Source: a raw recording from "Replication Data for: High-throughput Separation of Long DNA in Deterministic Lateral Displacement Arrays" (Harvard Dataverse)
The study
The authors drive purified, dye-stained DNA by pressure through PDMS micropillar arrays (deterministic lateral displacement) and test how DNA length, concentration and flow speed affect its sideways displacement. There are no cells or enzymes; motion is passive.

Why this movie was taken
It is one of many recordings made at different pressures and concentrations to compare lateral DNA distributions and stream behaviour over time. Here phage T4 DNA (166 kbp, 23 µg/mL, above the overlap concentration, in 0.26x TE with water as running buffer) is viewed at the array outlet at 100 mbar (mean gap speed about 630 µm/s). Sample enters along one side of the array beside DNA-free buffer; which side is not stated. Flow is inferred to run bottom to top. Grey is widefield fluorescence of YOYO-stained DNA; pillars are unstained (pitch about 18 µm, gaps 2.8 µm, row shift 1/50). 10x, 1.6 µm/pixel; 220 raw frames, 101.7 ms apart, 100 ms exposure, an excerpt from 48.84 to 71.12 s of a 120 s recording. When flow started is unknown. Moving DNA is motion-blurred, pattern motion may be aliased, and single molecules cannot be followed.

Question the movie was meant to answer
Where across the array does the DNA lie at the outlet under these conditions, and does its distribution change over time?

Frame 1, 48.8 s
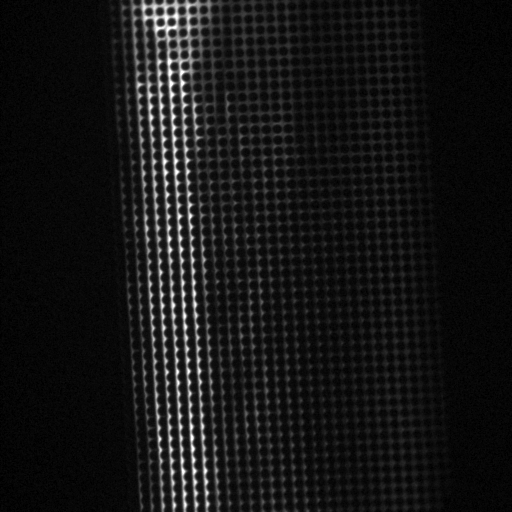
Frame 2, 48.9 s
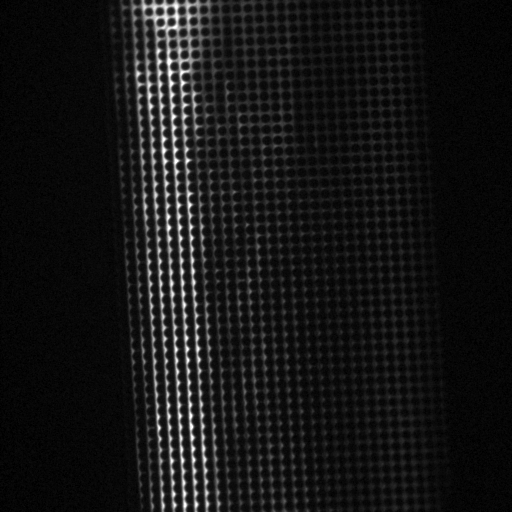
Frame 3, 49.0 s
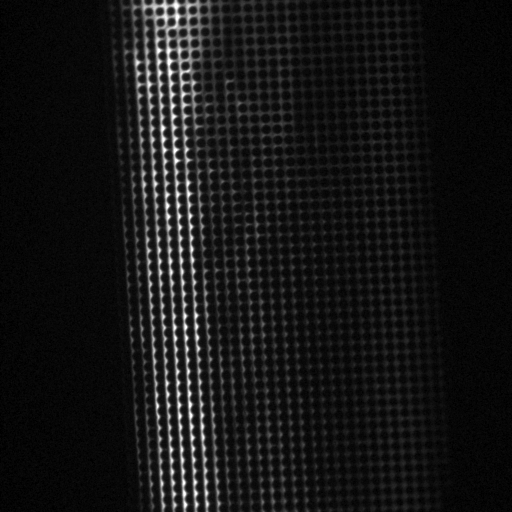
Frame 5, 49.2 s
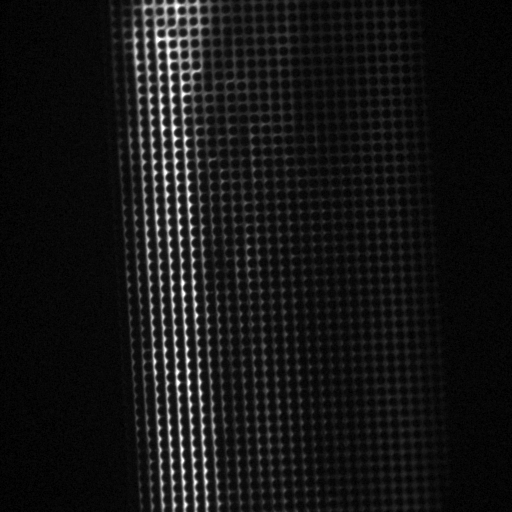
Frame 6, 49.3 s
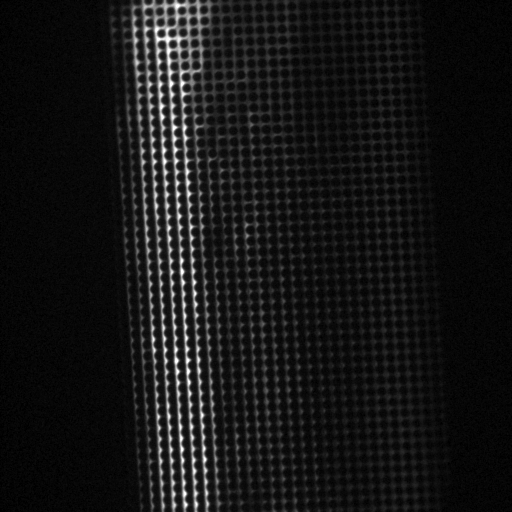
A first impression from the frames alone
A standing block of extra DNA signal forms repeatedly, with a sharp downstream face and a dimmer stretch after it. Seen: the weaker patch is often a local maximum along its own columns. At 58.3 s, and similarly at 55.1, 57.7, 59.6, 63.4 and 71.1 s, the spaces between pillars are brighter inside the block than both upstream and further downstream. Its outlet-facing edge is sharp and sometimes carries the brightest cross-bars. The block keeps returning within a limited range of rows and columns while streaks at about 300-500 µm/s pass through the region. The notes treat it as filling, which explains a rise in signal but not the drop beyond it. Established: with steady DNA flux along a lane, a local rise in amount means slower transport or local trapping, and a drop means faster transport, sideways loss or lower occupancy. Inference: this may be a jump-like zone of slowed, stress-loaded DNA that sheds or re-accelerates at its downstream face, rather than simply the start of a filled phase.

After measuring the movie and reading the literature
DNA slows and piles up at standing front
In one 22-second recording of DNA flowing through a forest of tiny pillars, the DNA slows about threefold at one fixed place and fills the spaces between pillars there, then mostly speeds up again and appears about one column to the side.

This rests on one recording. Slowing and sideways shift were not shown in a second movie, and DNA flux computed along single columns does not balance.

Concentrated T4 DNA is pushed upward through a pillar array. Through most of the view the dimmer DNA beside the dense stream runs in lanes, and the spaces between successive pillars hold little DNA. The first reader noticed a patch where those spaces are bright, with a sharp outlet-facing edge and a dimmer stretch beyond.

The patch is there, and is steadier than described. Averaged over 220 frames, inter-pillar signal in column 3 rises from about 5-6 to 20.8, falls to 8.7, then partly recovers, while the lanes stay nearly flat. It passes a peak test in 96-100% of frames in 5 of 5 columns; the same test fires in 28-53% of frames in a block-free stretch, and whole-cell signal passes in only 43-82%. There is no clear rhythm. It can be seen in single frames, so time averaging did not create it. The 100 ms exposure smears streaks over about three pillars, widefield imaging averages depth, and the excerpt covers 22 of 120 s, so permanence is claimed for that span only.

The proposed slowing is supported: lane streaks slow about threefold in 3 of 4 columns, as from 572 to 179 um/s in column 3, and regain at least 80% of upstream speed in 3 of 4; column 1 reaches only 388 um/s. Slowing starts before the face and also occurs in the dense stream. Upstream, streaks keep to their column in 8 of 8; past the face they match best one column to the right in 7 of 8. One column is the resolution limit, and this includes columns without the sharp block.

The simplest explanation is a standing border between lane flow with DNA-poor dead zones and flow that re-expands into the spaces. Geometry alone predicts 2.8-fold slowing. That cause is inferred. Stress loading and shedding are not shown.

What pins the front is unresolved. A weaker brightness pattern appears in 1 of 4 other movies, at 20 mbar. At 1000 mbar the filled region moves; at 3000 mbar there are static wedges; the low-concentration movie is no usable control. An array-end effect, pillar flaw or stuck DNA remains serious.

The source paper reports instabilities only at higher speed. The nearest opened paper, PMC10893274, describes dead zones, travelling waves and persistent local states in disordered arrays. What is left as new is one stationary boundary in a near-quadratic array. A bright-field image and a second device would decide whether it is self-organised.

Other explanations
1. Fixed geometry or partial obstruction sets the place (array end, uneven pillars, stuck DNA): about 0.5 as the cause of pinning, compatible with the main explanation. For: same rows throughout; a fixed bright speck near col 6, row -10; chevron in the 20 mbar movie; static wedges at 3000 mbar. Against: no fixed block at 1000 mbar. Needs a bright-field image; cannot be tested here.

2. Jump-like, stress-loaded zone that sheds DNA: about 0.15. For: slow then fast across a sharp face. Against: no rhythm, stress not measurable, geometry gives most of the slowing.

3. Simple onset of a filled phase: unlikely as a complete account, since signal drops beyond the face and speed recovers in 3 of 4 columns.

4. Adsorbed DNA glowing in place: about 0.1, not excluded. For: the inter-pillar signal stays put and correlates best at near-zero shift. Against: lane streaks are delayed there and block brightness varies (CV 0.18-0.20).

5. Uneven lighting, haze or display scaling: below 0.05. Lane and inter-pillar signals in the same cells differ, and haze subtraction keeps the peak. Common flicker could inflate the recovered speeds, whose zero-lag correlation is 0.2-0.4.

6. Flow from top to bottom: rejected, streaks move upward. Aliasing unlikely: cell averaging removes the lattice period.

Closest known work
Nearest: PMC10893274 (opened in passages; same group, 2024), 400 ug/mL lambda DNA in quadratic, hexagonal and disordered arrays. Same: DNA-poor stagnation zones between pillars; accumulation and shedding; in disordered arrays, stable and fluctuating states that last and reappear in the same places. Differs: in the quadratic array waves travel and time averages show no pattern. Left as new: one standing boundary in a near-quadratic sorting array with slowing, and a one-column shift, across it.

PMC10603618 (opened in passages; same group, 2023), triangular pillars. Same: stable DNA-depleted dead zones and abrupt accumulation as a wave passes. Differs: waves travel.

PMC9611613 (source, opened): stream instabilities at higher speed only.

Kawale et al. on dead-zone washing and the group's first wave paper are known only as cited in these papers; not opened.

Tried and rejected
Integer-frame correlations gave only coarse speeds, replaced by sub-frame delays with a synthetic test. Speeds right of col 6 (about 600-680 um/s) were set aside as likely common flicker or haze. Haze was removed with the pillar-interior signal and errors bootstrapped. The general peak detector fires nearly everywhere in the low-concentration movie. At 20 mbar correlations in the block columns were weak (0.15-0.5) and showed no reliable slowing. Flux conservation along single columns failed. A rhythm was sought and not found. Fixed spacing of blocks could not be tested: only one further weak band, about 8 rows on, lies in view. Not run: sideways-shift test in other movies, block-free control for the 20 mbar peaks, flat field, bright field.

